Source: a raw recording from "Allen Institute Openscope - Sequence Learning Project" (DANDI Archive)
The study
Awake, head-fixed mice on a running wheel passively watch three 2 s natural movie clips (A, B, C) while two-photon microscopy images four visual cortical areas at two depths. It asks whether cortical neurons come to predict a learned sequence, and whether this is common to several areas. Random-order sessions precede and follow training on repeated A-B-C.

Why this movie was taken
One of many recordings, not chosen for its content. Mouse 677038 (female, 102 days, Cux2-CreERT2;Camk2a-tTA;Ai93), lateromedial visual cortex (LM), 175 µm deep, 54 min into its first recorded training session, in the random-order block after 500 A-B-C repeats. GCaMP6f in upper-layer excitatory neurons brightens when a cell fires. Left: fluorescence. Right: same field, dF/F over each pixel's median in this clip, 0 to +61%; decreases do not show. Flickering speckle is noise. 142 frames, about 0.42 s apart (4 raw frames averaged), 0 to 59.26 s; 1.19 µm per pixel; motion-corrected, smoothed; single plane. Onsets (s): C 0.7, 4.8, 10.8, 26.8, 46.8, 52.8; B 6.8, 12.8, 14.8, 16.8, 20.8, 22.8, 24.8, 34.8, 36.8, 38.8, 42.8, 44.8, 54.8, 56.8; A 18.8, 40.8, 48.8, 58.8; grey otherwise. Running: slight at 3-9 s, sustained at about 33-54 s (3 s means up to 67 cm/s).

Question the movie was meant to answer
Which cells change brightness, when, and is there any relation to clips, grey screen or running?

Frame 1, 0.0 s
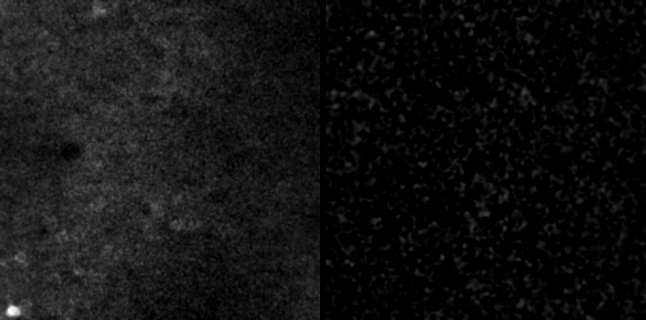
These are layer 2/3 excitatory neurons of LM, a higher visual area that receives input from V1 and exchanges feedback with it, caught just before clip C. When a neuron spikes, voltage-gated channels let calcium into its soma, GCaMP6f binds it and brightens within a fraction of a second, and the signal fades over roughly a second as calcium is cleared, so each 0.42 s frame reports recent firing, not single spikes. In other work, firing in this layer is sparse and depends on image content, locomotion and arousal. The experiment asks whether 500 A-B-C repeats have left these cells expecting an order that the random block now breaks; one minute can show only which cells fire and when.

At this moment the population is quiet, with the screen grey and the mouse not running: the dF/F panel holds only scattered speckle and no soma-sized event. The resting fluorescence comes mostly from diffuse neuropil, the mesh of dendrites and axons, with a few faint somata standing out and a dark round gap that is probably a blood vessel. One very bright cell body at the corner shows no matching dF/F rise, so it is near its own median; heavy indicator expression or steadily high calcium could explain it.

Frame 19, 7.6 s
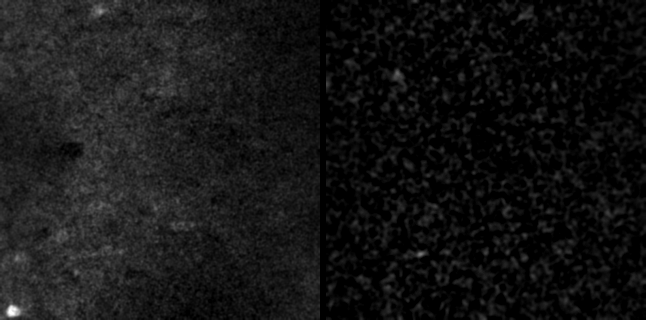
A few LM neurons now fire in brief, separate bursts, and two of them start at nearly the same point in both C clips. One soma near the lower edge brightens strongly at 1.3 s, 0.6 s into the first C, is close to baseline by 2.1 s, stays there through grey, and fires again from 5.5 to 6.3 s, starting 0.7 s into the next C. An upper-right soma follows more weakly, 1.0 s into the first C and 1.1 s into the second. A third, weak cell near the upper right edge is up at 1.3 and 5.0 s, both soon after C began. Two presentations make C-driven firing plausible for these cells, but not proven.

Late in C the cells differ: somata on the right side glow at 2.5 s in the first C, while lower-left and left-edge somata do so at 6.7 s in the second. In grey, a neuron just below the centre fires strongly from 3.8 s, about 1 s after C ended, and a right-edge neuron joins it at 4.2 s. Slight running began around then, so a clip-offset response, arousal or spontaneous firing could each explain it. B has so far recruited only faint signals, and the bright corner cell stays flat.

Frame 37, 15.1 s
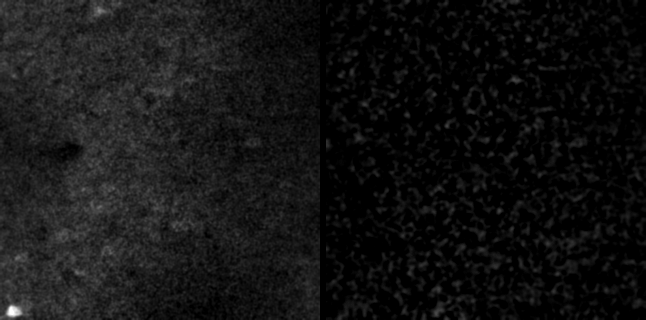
LM firing stays sparse, passing between different cells, and both neurons that fired early in the first two C clips do so again in the third. The lower-edge soma lights up strongly at 11.3 s, 0.5 s into C, and is dark again by 12.6 s. The upper-right soma follows at 11.8 s, 1.0 s in, its usual delay, together with a neuron left of centre. A third match for two cells strengthens the case for C-driven input, and this time the mouse was not running. Their fixed order suggests that each answers a different moment of the clip.

A possible B counterpart appears in the upper left: one soma is faintly up at 7.6 s and again from 13.4 to 13.9 s, 0.6 to 1.1 s into two B clips. The second time, a few other weak somata in the upper field join it; one of them was already active late in C.

A lower-right soma fires as B ends (8.8 s), from late-B drive or an offset response, and others fire in grey (10.1 s, near both side edges). At 15.1 s, 0.3 s into a repeated B, no soma stands out, possibly because responses to this clip develop later.

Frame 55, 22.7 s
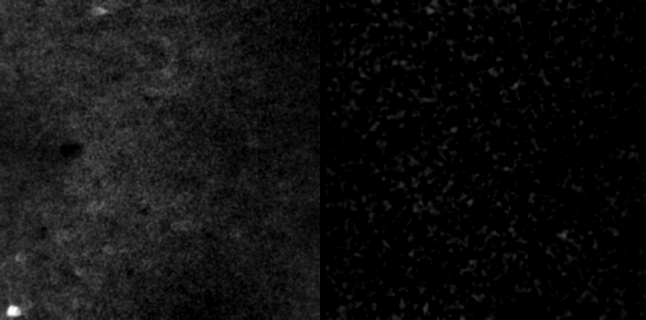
LM recruits one small group late in B and a different, more scattered one in the first A of this movie. At 18.5 s, 1.7 s into B, an upper-right soma fires strongly and a lower-right one more weakly. The upper-right cell was also up at 16.4 s, 1.6 s into the previous B, beside two weak central-right somata, and the lower-right cell is apparently the one that fired as the first B ended. Late-B drive is therefore plausible, although neither stands out at 22.7 s, late in another B. The upper-left B cell is only weakly up at 16.0 s and absent at 17.7 s, so it is unreliable.

In A, the active cells change. A lower-centre soma is up at 19.8 s; at 20.2 s, 1.4 s in, a lower-left neuron brightens as a ring of cytoplasm around its nucleus, with weaker somata near the lower edge, at the left edge and at upper right; another lower-field neuron fires at 20.6 s. All have faded by 21.4 s, when only a neuron beside the steadily bright corner cell stands out. Shared drive from A is plausible, but this is one presentation.

Background dF/F is lower at 20.2 and 22.7 s while the resting tissue pattern is unchanged, so less neuropil activity is likelier than a focus shift. With no running here, locomotion is not needed for these bursts.

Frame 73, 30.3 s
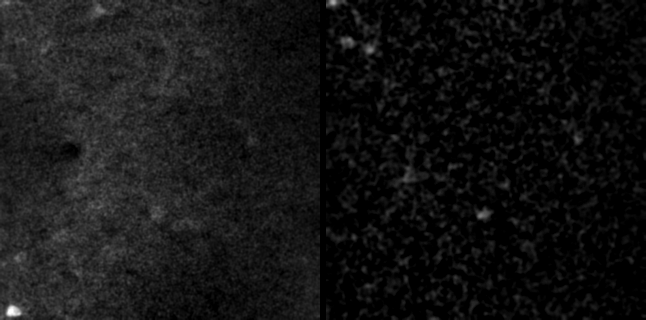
LM neurons keep taking turns in small, brief groups, and the fourth C recruits only one of the two early C cells. At 27.7 s, 0.9 s in, the upper-right soma that rose about 1 s into each earlier C fires again, more strongly than before (about 30% against 20%), beside a weaker upper-central cluster; all have faded by 29.0 s. The lower-edge neuron shows no rise at any point early in this C, so it failed on this trial, as cortical cells often do. One upper-central neuron had already flared strongly at 26.9 s, right at the change from B to C, too early to assign to C.

B recruits some late cells repeatedly: a right-edge soma is up at 24.4 and 26.5 s, 1.6 and 1.7 s into two successive Bs, and the lower-right soma fires again as a B ends, at 24.8 s. A lower-left soma at 25.2 s, 0.4 s into B, has no clear earlier match.

Grey does not silence the area. At 30.3 s, 1.5 s after C ended, several upper-left somata are active, with the neuron below the centre that burst in an earlier grey. A delayed offset response, spontaneous recurrent activity or an expected clip that never came could each explain this. The mouse is not running, so locomotion is not required.

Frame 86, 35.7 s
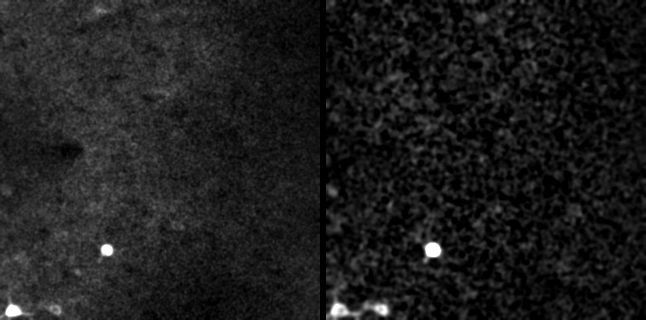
As the mouse starts sustained running, a group of LM neurons fires together in grey, and a strong response to B follows. The weak somatic signals fade to almost nothing by 31.9 s, then one neuron just above the steadily bright corner cell lights up at 32.8 s. At 33.2 to 33.6 s, 0.4 to 0.8 s into another grey and around running onset, at least five somata fire: one at the left edge, two in the left half, the neuron below the centre with a calcium-filled process, and one to its right. Most are faint by 34.0 s, when scattered weak somata join. Arousal could recruit them, but the neuron below the centre also burst in grey without running at 30.3 s, so spontaneous activity remains possible. An upper-central soma bright at 34.9 s was already rising at 34.5 s, before B.

At 35.3 s, 0.5 s into B, a lower-left neuron lights up as a ring, and by 35.7 s it is intense. Its faint resting ring was visible at the same place and size before running, so this is a real burst and not a cell moving into the plane. The corner cell rises for the first time, by about 40%, and its processes and a neighbour become visible. The field-wide dF/F rise is probably neuropil activity with running or B.

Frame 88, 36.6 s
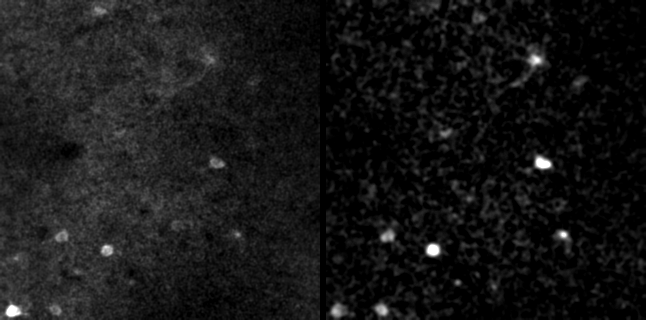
More LM neurons become active late in B, as the mouse runs, and they do so in sequence rather than together. At 36.1 s, 1.3 s into the clip, a soma at the upper edge and a spot in the upper centre are bright, but both have largely faded by 36.6 s. Meanwhile a central-right neuron goes from a faint ring to strong, and weaker lower-left and lower-right cells also rise. Separate timing fits individual firing. The lower-right cell is apparently the one that fired as several earlier Bs ended without running, so late-B drive is likely for it. The central-right neuron was not clearly active in those clips, so running may have helped to recruit it.

The intensely bright lower-left cell is now dimming into a ring around its nucleus, as expected of a burst followed by calcium clearance. A thin process runs from a newly bright upper-right soma toward the upper-central spot. The resting tissue pattern is unchanged, so a calcium rise along a dendrite is likelier than a dendrite moving into the plane.

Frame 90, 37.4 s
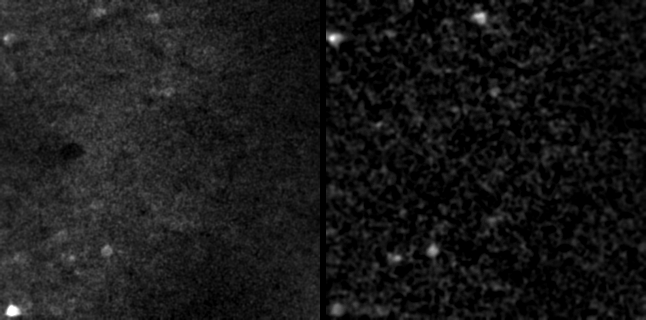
LM's late-B group shuts off as the clip repeats, and a different pair of cells marks the new onset. The central-right neuron falls from strong to faint by 37.0 s, 0.2 s into the new B, and is gone by 37.4 s; the upper-right spot and its thin process fade too. A loss of about 70% in one frame is ordinary here: neurons that fired while the mouse stood still dimmed just as fast, so calcium clearance explains it. The lower-right cell lasts one frame longer, into the new B, as independent firing would allow.

The lower-left cell is dim at 37.0 s and stays so at 37.4 s, 0.6 s into B. Beside it, a compact pair of spots, probably neighbouring somata, flares at 37.0 s and has mostly faded by 37.4 s; an onset response to B is possible, from one example.

At 37.4 s a left-edge soma appears and an upper-edge soma, apparently the one active during the previous B, brightens again. That cell was also weakly up 1.1 to 1.3 s into earlier Bs without running, so B drive is plausible.

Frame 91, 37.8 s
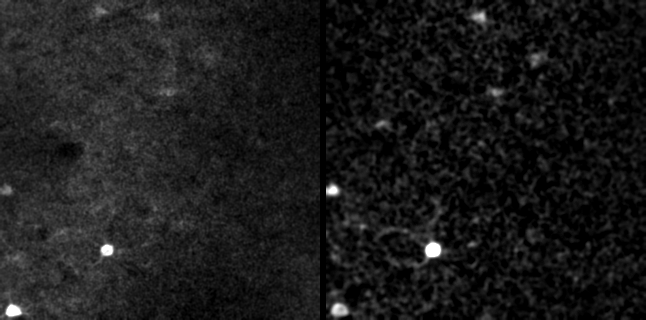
A lower-left LM neuron flares again at almost the same point in clip B: it goes from moderate to intensely bright by 37.8 s, 1.0 s into B, as it did 0.9 s into the previous B. The match makes a B-timed burst more plausible. Thin, curved processes appear around its soma, at least one joining it, as expected if calcium also rises in its dendrites. But similar moments in earlier Bs, without running, showed no such flare, so running might boost the response.

The corner cell rises again with it, by about 35%, as in the earlier flare, so it may share the same drive. Brain movement is a weaker rival: the lower-left cell's faint resting ring is in the plane between flares, and the surrounding tissue pattern stays the same.

Other cells change separately: the left-edge soma seen at 37.4 s vanishes while another lower on that edge appears, and the neighbouring pair fades. The upper-edge soma stays up, with weak upper-central and upper-right somata joining it. Such mixed rises and falls fit individual firing.

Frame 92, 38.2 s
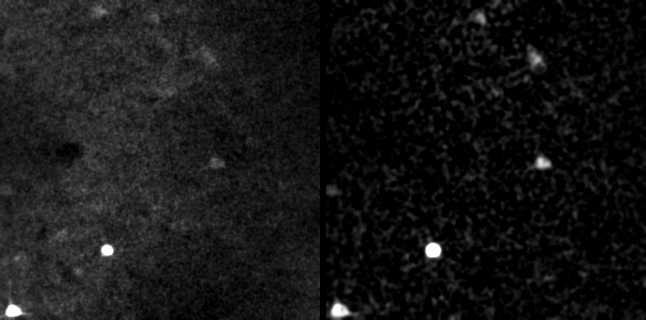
LM's late-B activity partly returns: 1.4 s into this B, a central-right neuron goes from invisible to clearly active, apparently the one that brightened late in the previous B. An upper-right soma strengthens too, also at a place active late in that B. This repeat makes B drive more plausible. Neither cell was clearly active in the B clips before running, so running may have raised their responses.

The lower-left neuron stays intensely bright, but its thin processes vanish. Dendrites clear calcium faster than the soma because of their high surface-to-volume ratio, so a burst could leave the soma glowing alone; saturation hides any somatic decline. The dimmer surrounding dF/F probably reflects quieter neuropil.

The left-edge soma drops from strong to faint within one frame, keeping about a quarter of its signal, which is typical of the bursts in this movie and needs no tissue movement. The upper-edge soma dims and the upper-central signal fades, while the corner cell stays strongly raised, at its peak together with the lower-left neuron.

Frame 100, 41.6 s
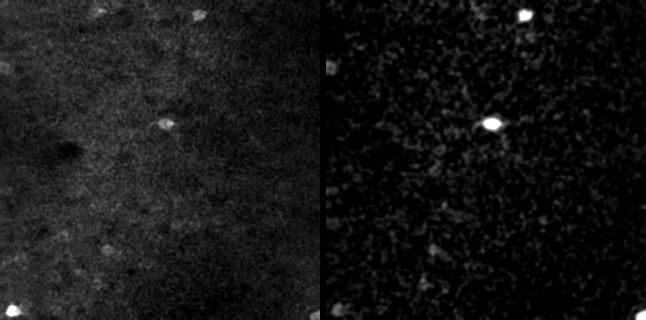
LM now repeats its late-B pattern for a third consecutive B, which favours clip-timed firing. The lower-left neuron fades to a ring, begins to rise at 39.5 s and flares at 39.9 s, 1.1 s into the new B, close to the 0.9 and 1.0 s of the last two; the corner cell rises with it again. The central-right and upper-right somata, gone by 39.5 s, return at 40.3 s, 1.5 s in, and the lower-right soma follows as the clip ends. The pair beside the lower-left neuron was also weakly up at 39.1 s, 0.3 s after onset. Because the lower-left flare was not seen in the B clips without running, locomotion may raise this cell's gain.

When A replaces B, the active group changes. Upper-left and lower-left somata light briefly at 41.2 s, 0.4 s into A; at 41.6 s a central neuron, an upper-edge soma and a lower-right corner cell are strong. Short processes flank the central soma, probably proximal dendrites filled with calcium. The B-timed neuron brightens slightly at 41.2 s, then decays almost to baseline by 41.6 s. A-driven firing is plausible: the corner position was faintly up in the first A too, though this is only the second.

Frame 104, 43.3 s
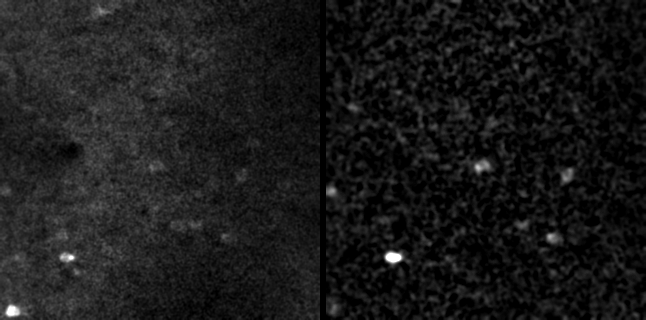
LM passes through a third small group late in A, then starts another as B begins. At 42.0 s, 1.2 s into A, a lower-left neuron near the lower edge and a left-edge soma fire strongly while the central neuron stays up. An elongated soma just below centre sends out a curved process, probably a calcium-filled dendrite. The first A weakly raised the same left-edge soma at 1.4 s and the same lower-edge one at 1.0 s, so A drive gains support.

By 42.4 s most have dropped to about a quarter or a third of their signal, the usual rate in this movie, so clearance is enough to explain it; the background falls too, probably because the neuropil is quieter.

At 42.9 s, within the first frame of B, a different lower-left soma or pair rises, and it is intense by 43.3 s, with weaker central and right-side somata joining. This pair also flared 0.2 s into B at 37.0 s and weakly 0.3 s into B at 39.1 s, so it marks a third B onset. Early B content or the clip change itself could drive it; with 0.42 s frames, anticipation cannot be excluded.

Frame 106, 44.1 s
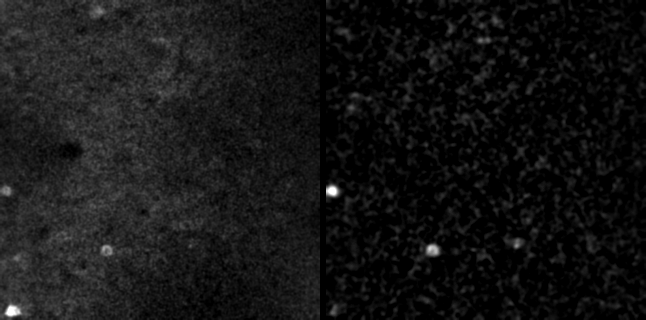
LM's early-B group gives way to two other neurons, with the mouse still running. The intense lower-left pair collapses to a faint trace by 43.7 s, keeping about a fifth of its signal, and the weaker central and right-side somata fade with it. Other bursts in this movie fade nearly as fast, so calcium clearance after brief firing can account for this.

A left-edge soma does the reverse, going from faint to intense by 43.7 s, 0.9 s into B, and staying bright at 44.1 s. It is in the place of the soma that flared 1.0 s into an earlier B during running, so B drive gains support. The same place was bright late in A at 42.0 s, so this cell seems to answer moments in both clips.

At 44.1 s, 1.3 s into B, a lower-left neuron appears as a ring of active cytoplasm around its nucleus. Its position is that of the B-timed neuron, but it reaches only about a quarter of its earlier brightness and comes later than the 0.9 to 1.1 s flares, so its response varies from trial to trial. Only one weak soma near the lower centre joins it; the full late-B group has not returned.

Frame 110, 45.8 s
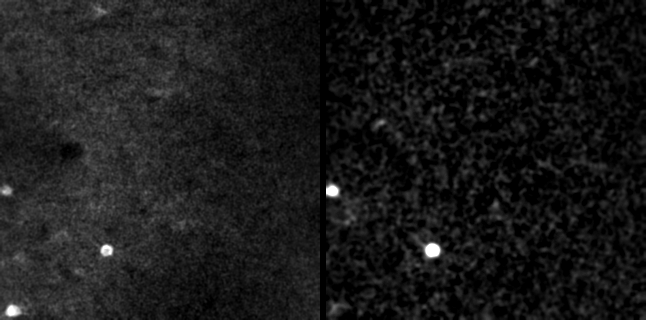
LM's weak late-B activity gives way to a sharp two-cell burst when B repeats, with the mouse still running. By 44.6 s, 1.8 s into the first B, the lower-left neuron has lost its signal and the left-edge soma has dimmed, while weak central, left-side and right-side somata rise together. Two of them, central-right and lower-right, are the late-B cells of the earlier running Bs, so that group has returned at lower strength. At 45.0 s, 0.2 s into the new B, the lower-left pair lights up again, as it did soon after the three previous B onsets with running, though more weakly. Almost all are gone by 45.4 s, 0.6 s in.

At 45.8 s, 1.0 s in, the left-edge and original lower-left neurons jump from almost nothing to intense in one frame. The flare of the lower-left neuron again falls at 0.9 to 1.1 s, as in the first three running Bs, and the left-edge soma nearly matches its 0.9 s rise in the previous B. Shared B drive, perhaps amplified by running, is the likelier cause. The corner cell barely changes this time, so it does not always follow the lower-left neuron.

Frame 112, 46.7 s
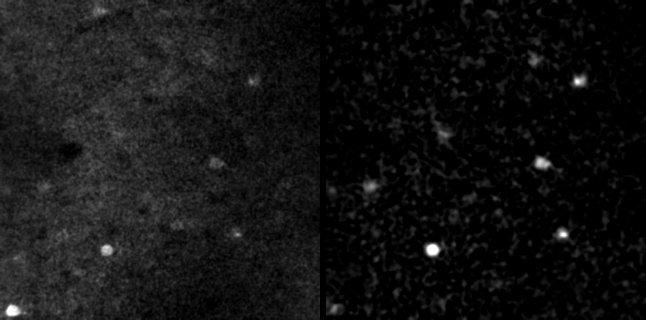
LM replays its late-B pattern again, passing activity from early-firing cells to a right-side group while the mouse runs. A central-right neuron appears at 46.2 s, 1.4 s into B, and strengthens by 46.7 s, when an upper-right and a lower-right soma join it. The central-right and lower-right cells have now been up late in all five running Bs, so B drive gains support and the weak fourth B looks like trial variability. The brightest upper-right soma lies nearer the right edge than the earlier upper-right one, which is only weakly up. C has not begun at 46.7 s, so it cannot be the cause, though anticipation could contribute.

The lower-left neuron peaks around 46.2 s and then dims, as expected of a burst followed by gradual clearance. The left-edge soma instead falls from intense to faint in one frame, while a soma a little farther in from that edge, also weakly up at 44.6 s, rises. A loss of that speed is common here, so separate firing explains both changes.

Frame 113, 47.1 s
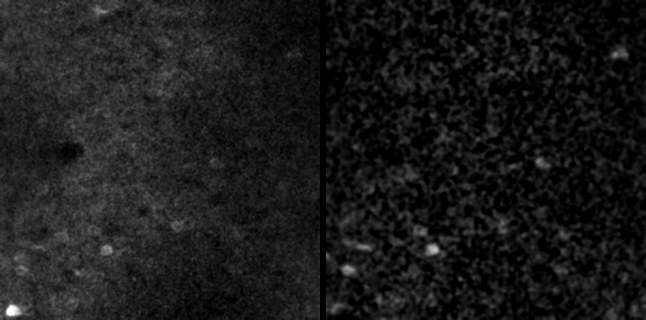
LM's late-B group shuts down as C replaces B, with the mouse still running. The upper-right and lower-right neurons lose most or all of their signal within one frame and the central-right one falls to a trace, while the lower-left B-timed neuron drops from saturated to moderate. Lost drive plus calcium clearance fits these declines, because most cells in this movie keep only a fifth to a third of a burst after one frame. Weak activity begins elsewhere at the same moment: in the lower left, a short streak, probably a dendrite segment, and two somata beside it.

At 0.3 s into C, a soma near the upper right edge becomes faintly active. A cell in that place was also up soon after two earlier C onsets, so C drive is possible, though the signals are weak. The lower-edge C candidate shows no clear rise, but its earlier responses began 0.5 to 0.7 s into C, so this is too soon to count as a failure.

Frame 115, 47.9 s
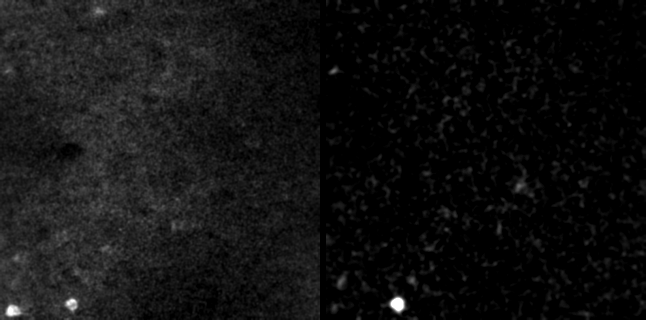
The lower-edge LM neuron that I suspected of responding to C fires again, which strengthens the case for C drive. A soma in the same place goes from no signal to saturated dF/F by 47.5 s, 0.7 s into C, and is still intense at 47.9 s, when its cytoplasm forms a ring around a darker nucleus. Its bursts in the first three C clips began at 0.5 to 0.7 s with little or no running, so this cell probably responds to early C content, and the missing fourth response looks like trial variability. This burst is about three times larger than those, so running may have amplified it. The upper-right C neuron does the opposite: it answered the first four C clips about 1 s in, but shows no rise here by 1.1 s.

Elsewhere activity drains away. The B-timed neuron is faint by 47.5 s and near baseline by 47.9 s, as expected after its drive ends, while the soma near the upper right edge fades within one frame. Only weak central and left-edge signals remain. The field-wide dF/F also falls, probably because the neuropil is quieter.

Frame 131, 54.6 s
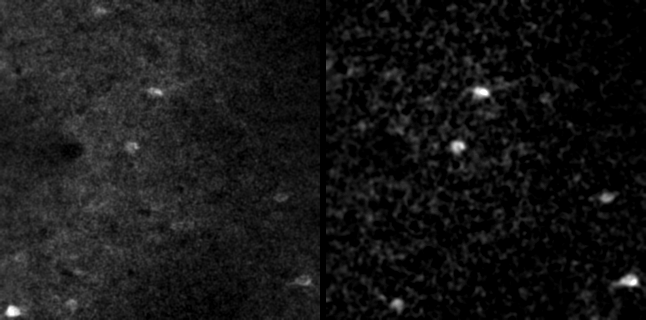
LM replays several clip-linked patterns around a silent grey gap. At 48.8 s, as C ends, two left-side neurons linked by a thin process and a left-edge cell fire strongly; one of the two and the edge cell were also up 1.9 s into the second C. At 49.2 s, 0.4 s into the third A, lower-left and lower-right-edge somata fire, the lower-left one as in the previous A. The lower-right corner cell peaks at 49.6 s, and by 50.0 s a lower-left neuron with calcium-filled proximal dendrites, a left-edge soma and a central neuron are up, closely matching the group 1.2 s into the previous A. A drive is now well supported, though both A clips came during running; the first, without it, raised these cells only weakly.

By 51.3 s, 0.5 s into grey, no soma is active despite continued running, so locomotion alone does not sustain these bursts.

The lower-edge C neuron rises again at 53.4 s, 0.6 s into C, so it has fired in five of six C clips, now at its size without running. The upper-right C cell follows at 53.8 s, also its fifth of six. A strong upper-central soma joins, then fades. At 54.6 s, still in C, two other upper-to-central somata and two right-side ones are active; one right-side soma also glowed 1.8 s into the first C, hinting at late-C drive.

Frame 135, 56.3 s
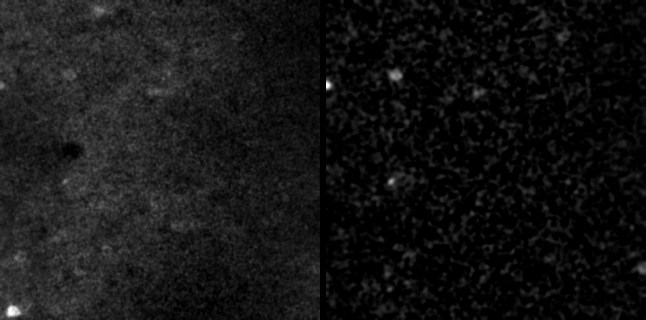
LM's late-C group winds down as B begins and running has just stopped, and the B pattern seen during running does not return. The lower-left B-timed neuron shows no flare 0.7 to 1.5 s into this B, and no clear central-right or upper-right late-B group is up at 56.3 s. The lower-left neuron's faint resting ring is still in the plane, so it is silent rather than out of focus. This fits locomotion raising those cells' response, though the single running bout does not prove it.

An upper-left soma instead becomes strong at 55.5 s, 0.7 s into B, and then dims as a ring. The soma in this place rose 0.6 to 1.2 s into three earlier Bs without running, and did little in the running ones, so B may recruit partly different cells in the two states. A left-edge soma brightens from 55.9 to 56.3 s.

The upper-central neuron peaks at 55.1 s, only 0.3 s into B and after starting in C, so C drive is likelier; it was also briefly up just after the first C. Its steady fade over about 1.2 s looks like calcium clearance.

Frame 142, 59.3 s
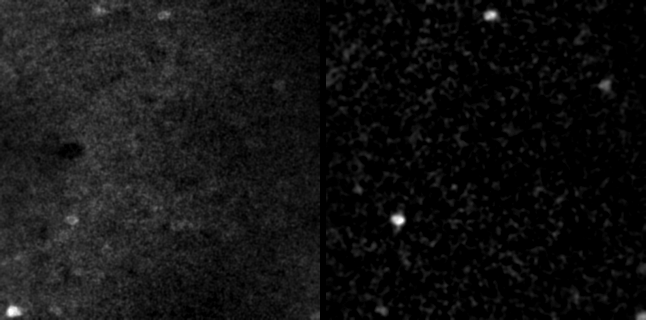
LM finishes with sparse, clip-timed relays that persist after running stops. At 56.7 s, 1.9 s into B, a right-side neuron fires, with a fainter neighbour, a right-edge soma and a weak upper-right soma. The upper-right and right-edge cells also fired 1.6 to 1.7 s into earlier Bs without running (16.4 and 18.5 s; 24.4 and 26.5 s), so running is not required for late-B activity. The right-side neuron is not the central-right cell of the running Bs, which stays quiet, so the active members differ.

The upper-left and left-edge somata seen at 56.3 s reappear at 57.6 to 58.0 s, 0.8 to 1.2 s into the second B, strengthening the case for B cells. At 58.4 s, a neuron beside the corner cell, which also flared in the first running B, and the right-edge soma jump up; both remain active as A begins, then fade.

By 59.3 s, 0.5 s into A, lower-left, upper-edge and lower-right-corner cells are active. Only the corner cell clearly matches the earlier A clips: it has now risen in all four, with and without running, though weakly in the first. The minute shows repeated visual responses with trial variability, but cannot separate learned expectation from image content.

